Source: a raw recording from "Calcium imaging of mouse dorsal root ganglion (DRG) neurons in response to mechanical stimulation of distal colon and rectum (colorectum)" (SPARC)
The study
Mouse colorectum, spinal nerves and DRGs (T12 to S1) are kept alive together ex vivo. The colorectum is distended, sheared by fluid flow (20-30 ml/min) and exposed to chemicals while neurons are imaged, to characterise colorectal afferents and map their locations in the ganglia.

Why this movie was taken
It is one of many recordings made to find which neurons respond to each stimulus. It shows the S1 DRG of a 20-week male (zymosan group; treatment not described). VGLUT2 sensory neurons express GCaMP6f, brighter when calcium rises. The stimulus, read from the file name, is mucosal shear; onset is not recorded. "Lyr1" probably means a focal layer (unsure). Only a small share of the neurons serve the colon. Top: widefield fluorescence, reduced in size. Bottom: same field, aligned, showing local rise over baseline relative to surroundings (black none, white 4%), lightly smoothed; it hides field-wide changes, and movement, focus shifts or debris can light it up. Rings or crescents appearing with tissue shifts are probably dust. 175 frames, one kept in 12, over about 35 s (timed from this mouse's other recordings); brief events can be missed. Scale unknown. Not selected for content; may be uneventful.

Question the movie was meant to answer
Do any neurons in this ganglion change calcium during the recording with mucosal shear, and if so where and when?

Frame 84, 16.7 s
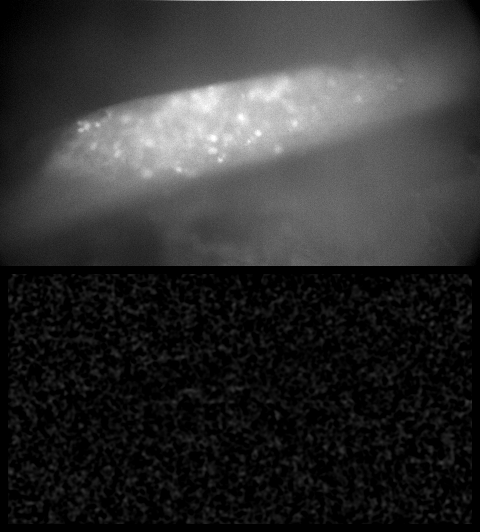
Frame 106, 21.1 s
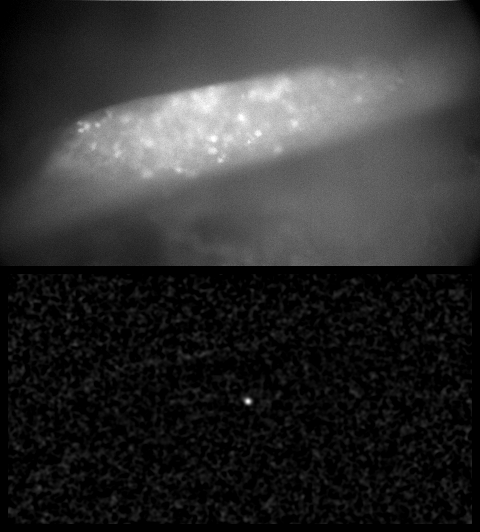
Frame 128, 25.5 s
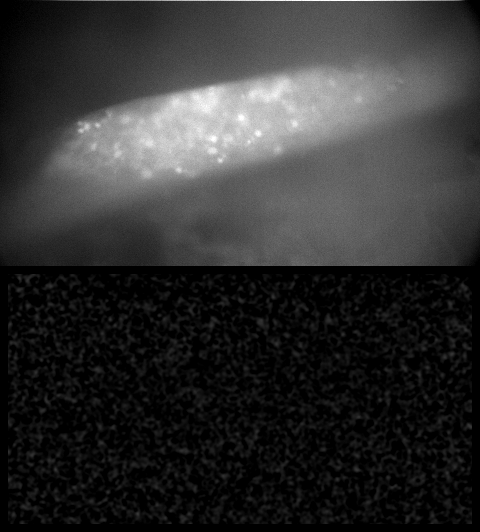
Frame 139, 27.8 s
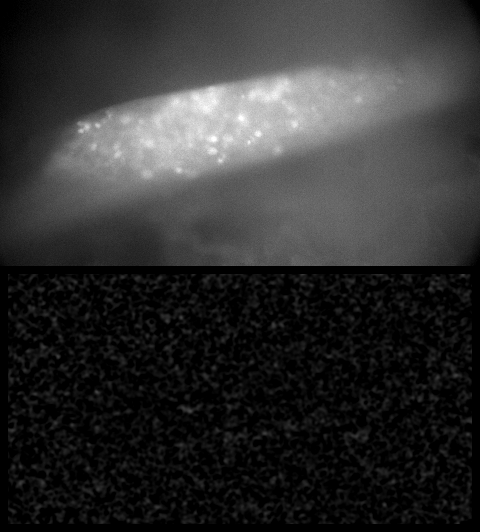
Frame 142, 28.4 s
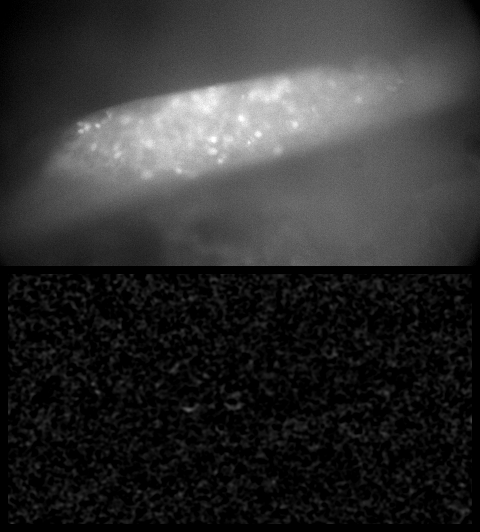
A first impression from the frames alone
One small neuron holds raised calcium for about six seconds, then tapers off. Seen: a fixed, filled spot is faint at 17.9 s, clear at 18.9 s, strong from 19.9 to 22.9 s, about half by 23.9 s, very faint at 24.9 s and gone by 25.5 s. Known: earlier notes cite recovery within 1 to 2 s for GCaMP6f in these somata (PMC6513768). Inference: the plateau needs repeated spikes, so this is an adapting or stimulus-length discharge rather than one burst. The summary reports that a spot at this position also brightened for about 4 s in another shear recording and more weakly in a distension recording. It could therefore be a true colorectal afferent with more than one mechanical modality, or a spontaneously active cell. It is the best responder candidate in the movie.

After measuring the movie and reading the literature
Flow-linked nerve cell also fired before a stimulus
One small cell in a mouse sacral sensory ganglion really does brighten for about six seconds during a colon-flow recording, but one of its three observed bursts (in a separate pressure recording) began about 2.4 seconds before the tissue moved, so the flow cannot be assumed to be what makes it fire.

What cannot be tested comes first: there is no stimulus-free recording, valve log or full-rate trace, so stimulus timing is inferred from tissue movement, and the conclusion that this cell is not driven by flow rests on 1 of 3 bursts in one animal.

Neurons serving the colorectum are rare in the S1 ganglion, so a single cell brightening in a shear movie is a candidate responder. The spot is real. In the deposited fluorescence it is a compact, cell-sized rise of 5.6%, about 12 times frame noise, from 17.9 to 24.3 s. Neighbouring soma, focus and residual movement do not follow it.

The same position brightens in 2 of 3 other movies of this ganglion, with centres agreeing within 0.7 pixel: the second shear movie (3.5%) and the Lyr2 distension movie (2-3%). Lyr1 distension shows only a diffuse drift.

The distension burst separates the readings. It begins at frame 12-13, while tissue position and background are flat until frame 24. In that still period its rise is 11.7 SD above all other ganglion pixels, and 11.5 without any registration, so alignment did not produce it. No further burst accompanies the later regular shifts. In the shear movies tissue shifts at frames 29-30 and 25-26, but the cell starts about 12 s and 8.5 s later, although main-movie background drifts from frame 17, leaving its flow onset less certain.

Measurements against this reading: 2 of 3 onsets fall within the presumed flow periods (P=0.23 for uniform timing), both shear movies have one, amplitudes are larger there, and none starts in 59.5 s of distension or 15.7 s after flow. A shear-evoked or shear-facilitated response therefore stays at about 24%, against 55% for ongoing bursting.

A plateau this long suggests repeated spikes, as single-spike transients recover in 1-2 s in these somata (PMC6513768); spikes were not seen. Keeping one frame in twelve hides spikes and adaptation, but could not create a spot lasting 32 kept frames; dilution by out-of-focus haze makes the percentages lower bounds. Dual modality is unlikely: the burst came before movement, and the same laboratory found no muscular-mucosal cells in S1. Colonic contraction remains possible (13%) and untested.

The source papers describe evoked responses; word searches found nothing on spontaneous firing. Spontaneous calcium activity in mouse DRG neurons is established (PMC11017743). What is new is only this instance and its warning: on shear recordings alone, this cell could pass as a mucosal afferent.

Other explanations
1. Shear-evoked or shear-facilitated firing, with the pre-movement burst spontaneous or left from an earlier stimulus: about 24%. For: a burst in 2 of 2 shear movies, stronger than in distension, both ending before the late shift at frames 135-144. Against: long lags that differ by about 3.5 s; the cell fires without measured movement.
2. Afferent driven by the colon's own contractions: about 13%. For: smooth, irregular bursts lasting seconds. Against: no matching residual tissue movement, though gut movement was not recorded. Untested.
3. Dual-modality (shear and distension) afferent, as the first reader suggested: about 4%. For: the valve could open before the tissue moves, and the Lyr2 distension burst peaks at frames 24-25, as movement starts. Against: onset precedes movement by over 2 s; no burst at the later steps; none in Lyr1 distension; PMC6513768 found no muscular-mucosal cells in S1.
4. Artefact (focus, dust, registration, display): about 2%. Against: filled spot, fixed on tissue, seen in unregistered raw panel, flat neighbours.
About 2% is left for other causes. Adaptation (the first reader's "adapting discharge") is not shown: firing rate cannot be read at 5 frames/s.

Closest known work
Nearest: PMC6513768 (opened), same lab, mouse line and stimuli. Single-spike transients recover in 1-2 s and sum above 0.5 Hz; S1 cells are mucosal, LT or HT muscular, none muscular-mucosal. Differs: evoked responses; no statement on spontaneous bursts in the passages returned.
PMC7991386 (opened): shear spikes usually below 2 Hz; transient 1.31 s at 0.5 Hz; evoked only.
PMC11017743 (opened): spontaneous calcium transients in mouse L4 DRG neurons in inflammatory models, in vivo, GCaMP6s, lidocaine-silenced (its arthritis group difference was not significant). Same kind of activity; differs in ganglion and preparation.
PMC3791392 (opened): ongoing transients in colonic afferent endings under maintained stretch, muscle paralysed.
Left as new: only the single instance, one S1 cell with a burst before movement and two during shear recordings.

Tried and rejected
Motion, focus or registration as cause: unwrapped displacement, sharpness and neighbours do not follow the event; the pre-movement burst survives without registration. Response in Lyr1 distension: no compact focus. Lyr1 and Lyr2 as simultaneous planes of one run: event-to-shift lags differ by about 18 frames in shear. Top-row brightness as a motion trace: partly an edge-fill artefact, so only fill steps, residual shifts and background were used. Site (78,361) in Lyr2 shear, active from frame 5 and before its shift at frame 25-26: compact and weakly correlated with motion (-0.3, 0.29), a possible second ongoing cell, but with fast on-off steps and not seen at the main-movie position, so not relied on. Another mouse's shear movie: many fluctuating sites, one late plateau (frames 60-88); stimulus time unknown, so not used as a control.

